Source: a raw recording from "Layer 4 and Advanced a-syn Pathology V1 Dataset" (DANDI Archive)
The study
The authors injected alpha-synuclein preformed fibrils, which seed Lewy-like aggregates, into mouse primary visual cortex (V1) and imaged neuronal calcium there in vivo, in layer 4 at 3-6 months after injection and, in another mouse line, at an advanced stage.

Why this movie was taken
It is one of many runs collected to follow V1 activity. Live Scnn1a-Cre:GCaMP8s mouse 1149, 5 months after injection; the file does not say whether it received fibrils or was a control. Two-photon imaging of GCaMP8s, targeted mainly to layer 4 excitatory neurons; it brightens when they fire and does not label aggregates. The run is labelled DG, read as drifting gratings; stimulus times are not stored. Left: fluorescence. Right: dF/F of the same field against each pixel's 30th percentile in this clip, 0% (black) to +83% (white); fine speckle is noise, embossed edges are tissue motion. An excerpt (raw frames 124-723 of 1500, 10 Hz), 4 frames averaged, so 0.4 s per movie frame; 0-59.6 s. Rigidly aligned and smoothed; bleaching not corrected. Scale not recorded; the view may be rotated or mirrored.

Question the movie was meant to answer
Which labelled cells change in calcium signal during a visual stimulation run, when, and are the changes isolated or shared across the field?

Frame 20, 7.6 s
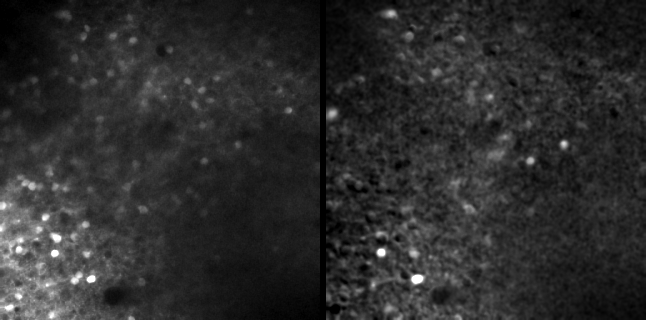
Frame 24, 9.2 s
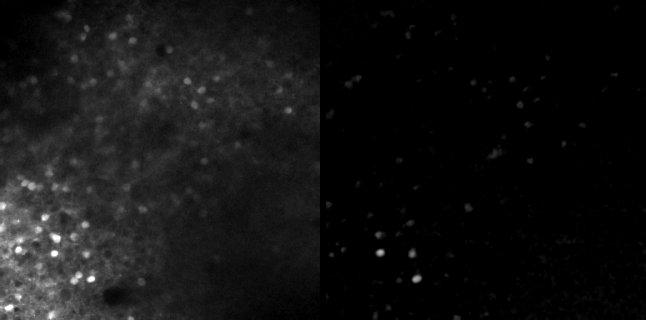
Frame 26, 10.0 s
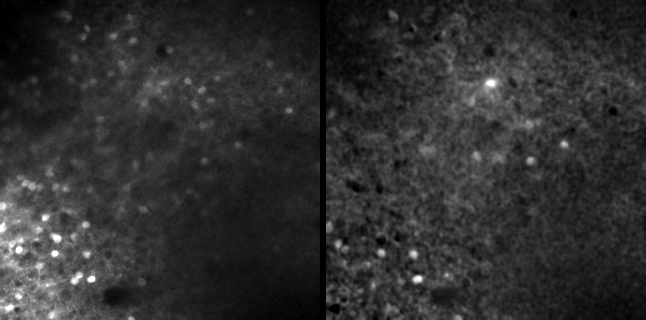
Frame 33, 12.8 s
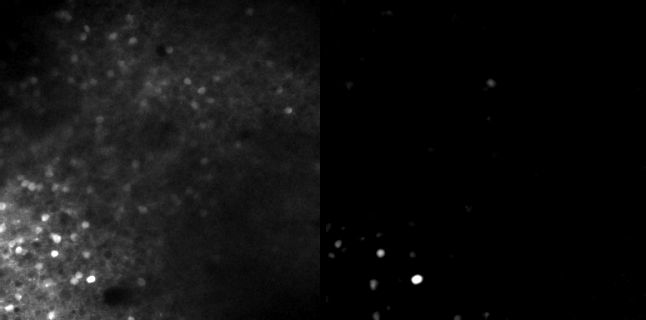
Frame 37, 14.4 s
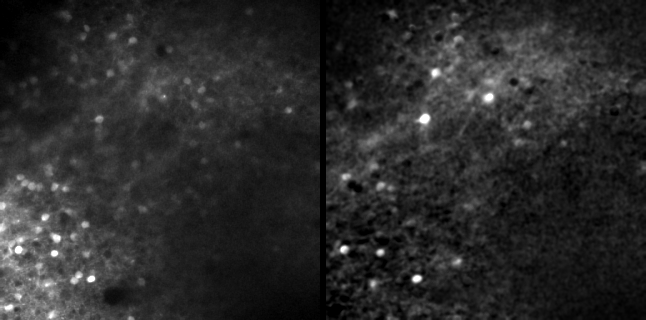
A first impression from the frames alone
A soma that stays dark through the early surges becomes one of the strongest cells at 52-55 s. Seen: on the close-ups, a dark disc (sometimes a touching pair) sits at about the same place at 1.6, 10.0, 14.4-16.8, 20.4-23.6 and 27.2 s while the tissue around it brightens. At 52.4-54.8 s a bright soma occupies what looks like the same place, within less than a soma width by eye. Established: in dF/F against each pixel's own percentile, a disc is dark when its signal fails to rise with the surroundings. Inference: the simplest reading is a neuron outside the imaged plane early and brought into it by the later tissue steps. A more interesting one is a neuron held quiet, for example suppressed by some gratings, that later fires a real burst. Its dimming at 53.6 s and strong return by 54.8 s, when its neighbour does not return, favours some real calcium change on top of any focal effect. The notes treat dark discs and late bursts as unrelated.

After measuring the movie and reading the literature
A bright cell that only looks dark
A nerve cell seemed silent early and strongly active later, but it was in view and bright all along: it looks dark when the background light rises mainly because it is already bright, and it had also brightened clearly near the start.

The first reader saw a dark disc at the edge of the bright patch during early brightenings, and a strong cell at the same place at 52-55 s. The place is right: disc and cell share a centre within 0-2 px, and the 'touching pair' is this soma, A, plus its neighbour.

The story is mostly wrong. Stimulus times, depth data and a structural channel are missing, so what drove the cell cannot be tested. But in raw fluorescence A is never dark: it is a sharp soma, about 2.4 times brighter than its surroundings, with the same centre early and late. Nor is it silent: at 2-8 s its contrast rises about 75%, rank 9 of 264.

The processing makes most of the disc. The right panel divides each pixel by its own baseline. In 15 of 15 surge frames A's raw light is above its trough median, yet A appears darker than its ring in 15 of 15. A synthetic cell of constant brightness with the same added background gives a disc of 12-14 points, against 17.6 measured; the rest is unexplained and partly depends on the baseline percentile. Contrast loss on surges is nil on average (-0.6 of 672 units, 95% -34 to +35). The test catches a 10% suppression 97% of the time and a 5% one only 57%, so mild suppression remains possible. Additive neuropil light in V1 somata is well known.

The late burst is not made by that division, since it stands in raw light. A first steps up at 49.6 s as the rest of the image changes, which suggests a tissue shift. It then peaks at 52.4 and 54.8 s and falls back between, while the surrounding structure stays steady. That focus predictor explains only half of A's variance, so it limits focus rather than excluding it. Neighbour B joins the first peak more than the second. Averaging four frames could blunt but not create the peaks; the 60 s excerpt cannot say whether they are rare. Spiking is my inference.

Bright quiet somata show discs more often than dim ones here (22 of 36 against 9 of 150) and in four of five other movies; the fifth has none. A stricter correlation held in two of five, and in mouse 1151 19 of 39 disc cells did lose contrast.

One result goes against a tidy ending. In all three movies of this mouse, deeper-disc cells rise more late, even after controlling for brightness; two of three other mice show the reverse. I cannot explain it, but corrected suppression does not track it in this mouse. Fibril treatment is unknown. For A, this is mainly a display artefact joined to a routine response.

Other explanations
R1, out of plane early, brought in later. Against: A's outline has the same centre (within 0.2 px) in the 0-30 s mean and it brightens at 2-8 s. Survives only as a share of the 49.6 s step. About 3% as the disc's cause.
R2, suppressed during surges. Against: no contrast loss. Power: planted suppressions of 15, 10, 8, 5 and 3% are detected in 100, 97, 92, 57 and 26% of resamples. So 8% or more is unlikely; less is open, as is suppression tied to unknown gratings. About 6%.
R3, late peaks purely focal or motion. Against: flat predictor at the peaks, A falls back between them, B has another time course. For: the predictor is incomplete. About 7%.
R4, laser or gain flicker makes the surges. For: relative slopes are similar everywhere (0.96-1.16, even over a vessel). Against: pure gain would take A to about 1686 and it reaches 1463. Unlikely alone; neuropil and scattered light are not separated.
R5, two overlapping cells: not needed; centres agree within 2 px. About 2%.

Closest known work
Nearest: PMC5823956 (opened, passages), FISSA: soma signal is a linear, additive mix with neuropil, and strong neuropil yields false negative transients after subtraction. Same: additive background makes a soma look falsely negative. Differs: by subtraction, not by division by a bright baseline.
PMC5519560 (opened, passages): drifting gratings drive strong neuropil signals, coherent in mouse V1 to at least 200 um; 0.6 x ring subtracted from somata. Same setting; differs in layer 2/3, OGB/GCaMP6s; the passages read do not describe dark discs.
PMC7318612 (opened, search words matched nothing; abstract only): depth-motion artefacts. Relevant to the 49.6 s step; synaptic imaging.
PMC8643497 (opened, passages): cortical calcium imaging after striatal alpha-synuclein seeding, neuropil corrected; passages read do not report this pattern.
What is left as new: nothing biological; only a worked example of the display effect.

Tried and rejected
- Drift tracked: about 1 px in y overall; jumps after 49 s are whole-pixel alignment toggles, and the rise at 52.0 s precedes the toggle at 52.4 s.
- Disc depth against brightness: weak over all cells (rho -0.15 to -0.23), stronger in quiet cells (-0.29).
- Disc cells among the top late tenth: 15 v 5.4 expected here, 11 v 5.3 in the 6-month movie, 8 v 5.2 (not significant) in the other same-mouse movie; no excess in the other mice. Controlling for brightness did not remove it, contrary to my expectation.
- In mouse 1151, 19 of 39 disc cells did lose over 3% of baseline, so there the bright-cell effect does not explain all discs; its darkest spots sit on bright structure in only 5 of 15.
- The neighbour soma's contrast rose on surges rather than falling (+64, 95% -1 to +142).
- Coactivity at 52.0-52.4 s is not unusual: 5 cells against a median of 2 and a 95th percentile of 7 per frame.
- Matching A in other sessions failed.

